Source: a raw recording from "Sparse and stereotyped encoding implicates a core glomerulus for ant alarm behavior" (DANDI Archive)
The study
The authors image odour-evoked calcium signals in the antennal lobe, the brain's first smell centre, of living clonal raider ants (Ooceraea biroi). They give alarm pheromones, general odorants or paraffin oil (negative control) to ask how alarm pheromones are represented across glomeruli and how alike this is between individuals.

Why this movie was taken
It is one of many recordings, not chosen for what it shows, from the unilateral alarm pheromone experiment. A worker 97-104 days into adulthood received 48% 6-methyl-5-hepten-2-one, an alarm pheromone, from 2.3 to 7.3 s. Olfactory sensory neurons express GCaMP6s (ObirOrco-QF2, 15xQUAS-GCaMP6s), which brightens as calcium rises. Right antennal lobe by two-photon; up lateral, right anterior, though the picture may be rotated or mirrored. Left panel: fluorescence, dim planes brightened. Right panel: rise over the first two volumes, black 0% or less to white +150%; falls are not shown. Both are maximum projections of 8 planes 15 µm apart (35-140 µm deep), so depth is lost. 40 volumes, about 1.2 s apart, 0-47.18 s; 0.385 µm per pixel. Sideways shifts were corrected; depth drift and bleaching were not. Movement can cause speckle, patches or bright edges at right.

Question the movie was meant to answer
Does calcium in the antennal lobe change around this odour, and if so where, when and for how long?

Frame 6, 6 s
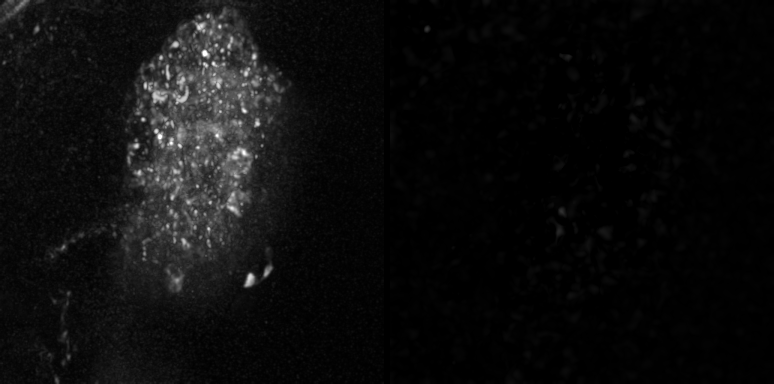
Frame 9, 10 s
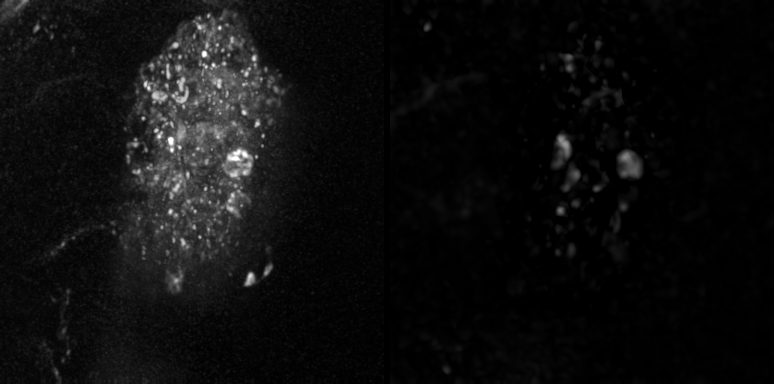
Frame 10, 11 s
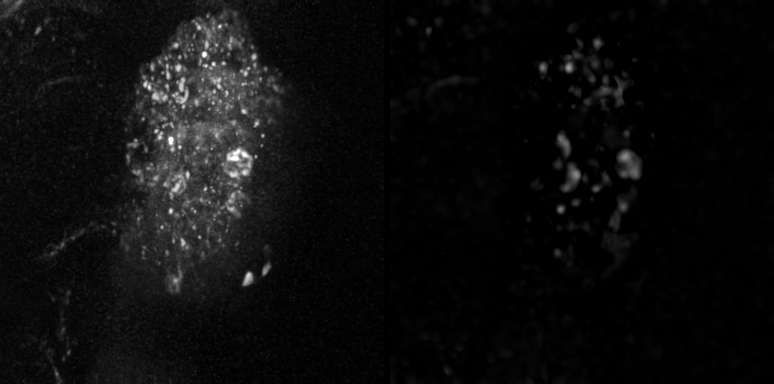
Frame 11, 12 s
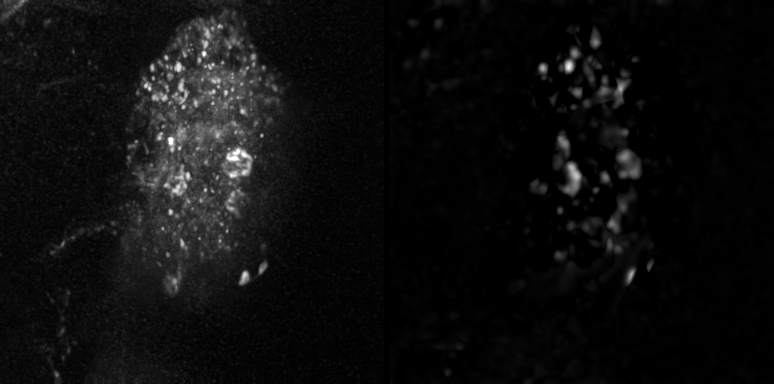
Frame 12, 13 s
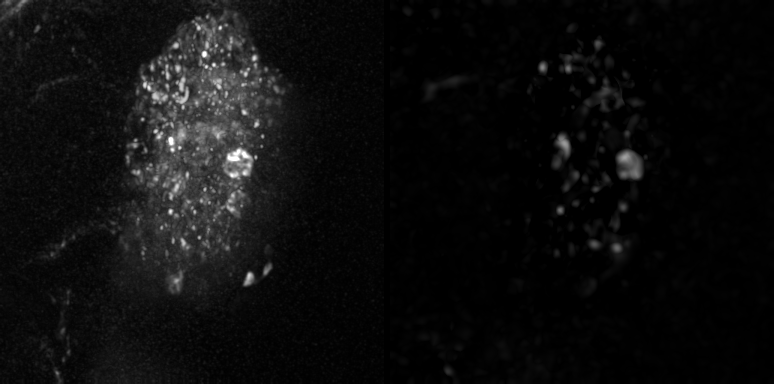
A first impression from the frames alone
Sensory input to one glomerulus keeps building for about 13 s after a 5 s alarm pheromone pulse and outlasts it by about 40 s. Seen: the same ball of terminals brightens from about 6 s, peaks near 21 s, is still strong at 25-29 s when most scattered spots are absent, and ends above its starting level. Known: GCaMP6s normally loses most of its signal within seconds once firing stops, so indicator kinetics cannot explain a signal that is still growing. Inference: either these sensory neurons keep firing (slow ligand unbinding, slow odour clearance around the sensilla, self-sustained firing) or ketone lingers at the antenna. A persistent input trace could keep an alarm state going after the odour has gone. According to the summary, the same glomerulus stays raised in a second trial of this ant, and a similarly placed one does so in a steadier ant.

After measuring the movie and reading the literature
One ant smell centre stays lit long afterwards
After a five-second puff of alarm odour, the nerve endings in one spot of an ant's first smell centre brighten for many seconds in all six recordings checked and stay clearly bright to the end, about 40 seconds later, in four of them (only two of these free of serious movement trouble), but neither the odour at the antenna nor a no-odour control could be checked.

What cannot be said comes first. Odour at the antenna was not measured, no oil or other-odour control was available, and there is no structural marker. So why the signal lasts is untested.

What is seen: in the main movie one compact ball of sensory terminals starts to brighten at 6-7 s, reaches half height near 10 s and 84% by 14.5 s, creeps to a maximum at 20-25 s and has not returned by 47 s. A rise at the matching place beats all 400 random lobe patches in frames 11-25 in 6 of 6 recordings. Persistence to the last five frames beats all patches in 4 of 6. Only two of those four are clean: a very still recording at 48% (16000350) and one at 3% (15995400). The main movie passes narrowly (0.65 against 0.63) and 16000746 shifted during the pulse. The same ant's second 48% trial fails narrowly (6 of 400 patches higher) and 15992496 fails (39 of 400).

Projection matters. Planes lie 15 um apart and the ball is about 10 um wide, so a small depth shift could shape the creep and tail. The main movie moved at 12 and 30 s, and a neighbour fell by half. This is unlikely to explain the rise itself, which repeats and occurs in the still recording.

Cause. Late decline constants of about 20-68 s are too long for the indicator alone. The '13 s of building' is counted from the valve command; the same laboratory treats frames 1-5 as before responses are typically detected and frames 9-14 as the peak, so the real pulse is probably later (inference). Lingering odour read by a sensitive channel is my preferred account, about 60%; persistence in the receptor neurons about 20%. For the latter, one spot in 16000350 returns to baseline while the glomerulus stays up. Against it, the main movie's other responding spot persists about as well, and a second spot I had used as evidence falls within the null once bleaching is corrected. Dose gives no clear trend in six recordings.

In print: the source paper could not be opened. The nearest paper opened, PMC11265976 from the same group, plots time series of the 'panic glomeruli', including earlier 90-day ants, integrates to frame 40 and reports slower decline of one to 3-hexanone in old ants. Minutes-long firing after short puffs is known in flies. What is left is a further case: another alarm pheromone, raised to the end in 4 of 6 recordings, cause open. A photoionisation detector at the antenna would go furthest in deciding it.

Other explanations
1. Receptor-level persistence (slow unbinding or self-sustained firing), about 20%. For: the dissociation in 16000350, clear in 1 comparator spot of 1 movie, and weak in 15995400 (y155, x153, +0.22 to -0.06; null p95 0.13-0.23); late decline constants of 20-68 s in four movies, too long for GCaMP6s alone (established knowledge); fly precedent. Against: the main-movie comparator keeps 73% of its early level while the glomerulus keeps 62% of its peak-window level; different sensitivity or adaptation would also dissociate spots. Two comparators I first leaned on or listed do not stand: y140, x146 in 16000350 is within the null p95 after bleaching correction, and y182, x187 in 15995400 is negative.
2. Slow calcium handling or modulation in terminals without spikes, about 10%; untestable here, fly terminals show prolonged calcium after PID-checked pulses.
3. Depth drift or movement: about 5% for the whole rise, but much more likely (perhaps 30%) to shape the slow creep and tail of the main movie. For: movement at 12 and 30 s, falling neighbours in two movies, 15 um plane spacing against a ball about 10 um wide. Against: 6 of 6 rises at the matching place; still ant 16000350 (similarity >=0.86).
4. Indicator kinetics alone, about 2%.

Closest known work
Nearest: PMC11265976 (opened): same species, transgenic line, indicator and odour panel family; plots glomerular time series and reports that PGb responses to 3-hexanone decline more slowly in old than young ants. Left as new: this alarm pheromone, with a measured end-of-clip level in 4 of 6 recordings; not a new kind of event.
PMC4735300 (opened, passages): fly Or42b neurons fire for minutes after a 0.5 s puff of certain odours, shown with spikes. Differs: fly, other ligands; mechanism shown there, not here.
PMC5960692 (opened, passages): prolonged post-odour calcium in fly receptor terminals with PID-checked pulses. Differs: fly, other odours and indicators.
PMC11449909 (search abstract only): duration coding in moth pheromone receptor neurons.

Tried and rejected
Display artefact: the left panel shows the same rise. Could projection or processing make it? No averaging or excerpting was done, and the first two volumes as baseline do not matter (frames 1-5 give the same picture). Maximum projection of planes 15 um apart can turn a small depth shift into a brightness change and can switch planes unseen; it cannot readily give 6 of 6 rises at the matching place, but could shape creep and tail. Dividing by a bleaching lobe lifts late values, so raw values are given too. The right panel hides falls and is not bleaching-corrected, which makes weak spots look as if they fade to 0; this undid one of my earlier dissociation claims. Sideways drift <=0.6 px in five movies. First ROI in 15992496 was misplaced, redone. 'Outlasts by about 40 s' is the end of the clip, not a measured duration.

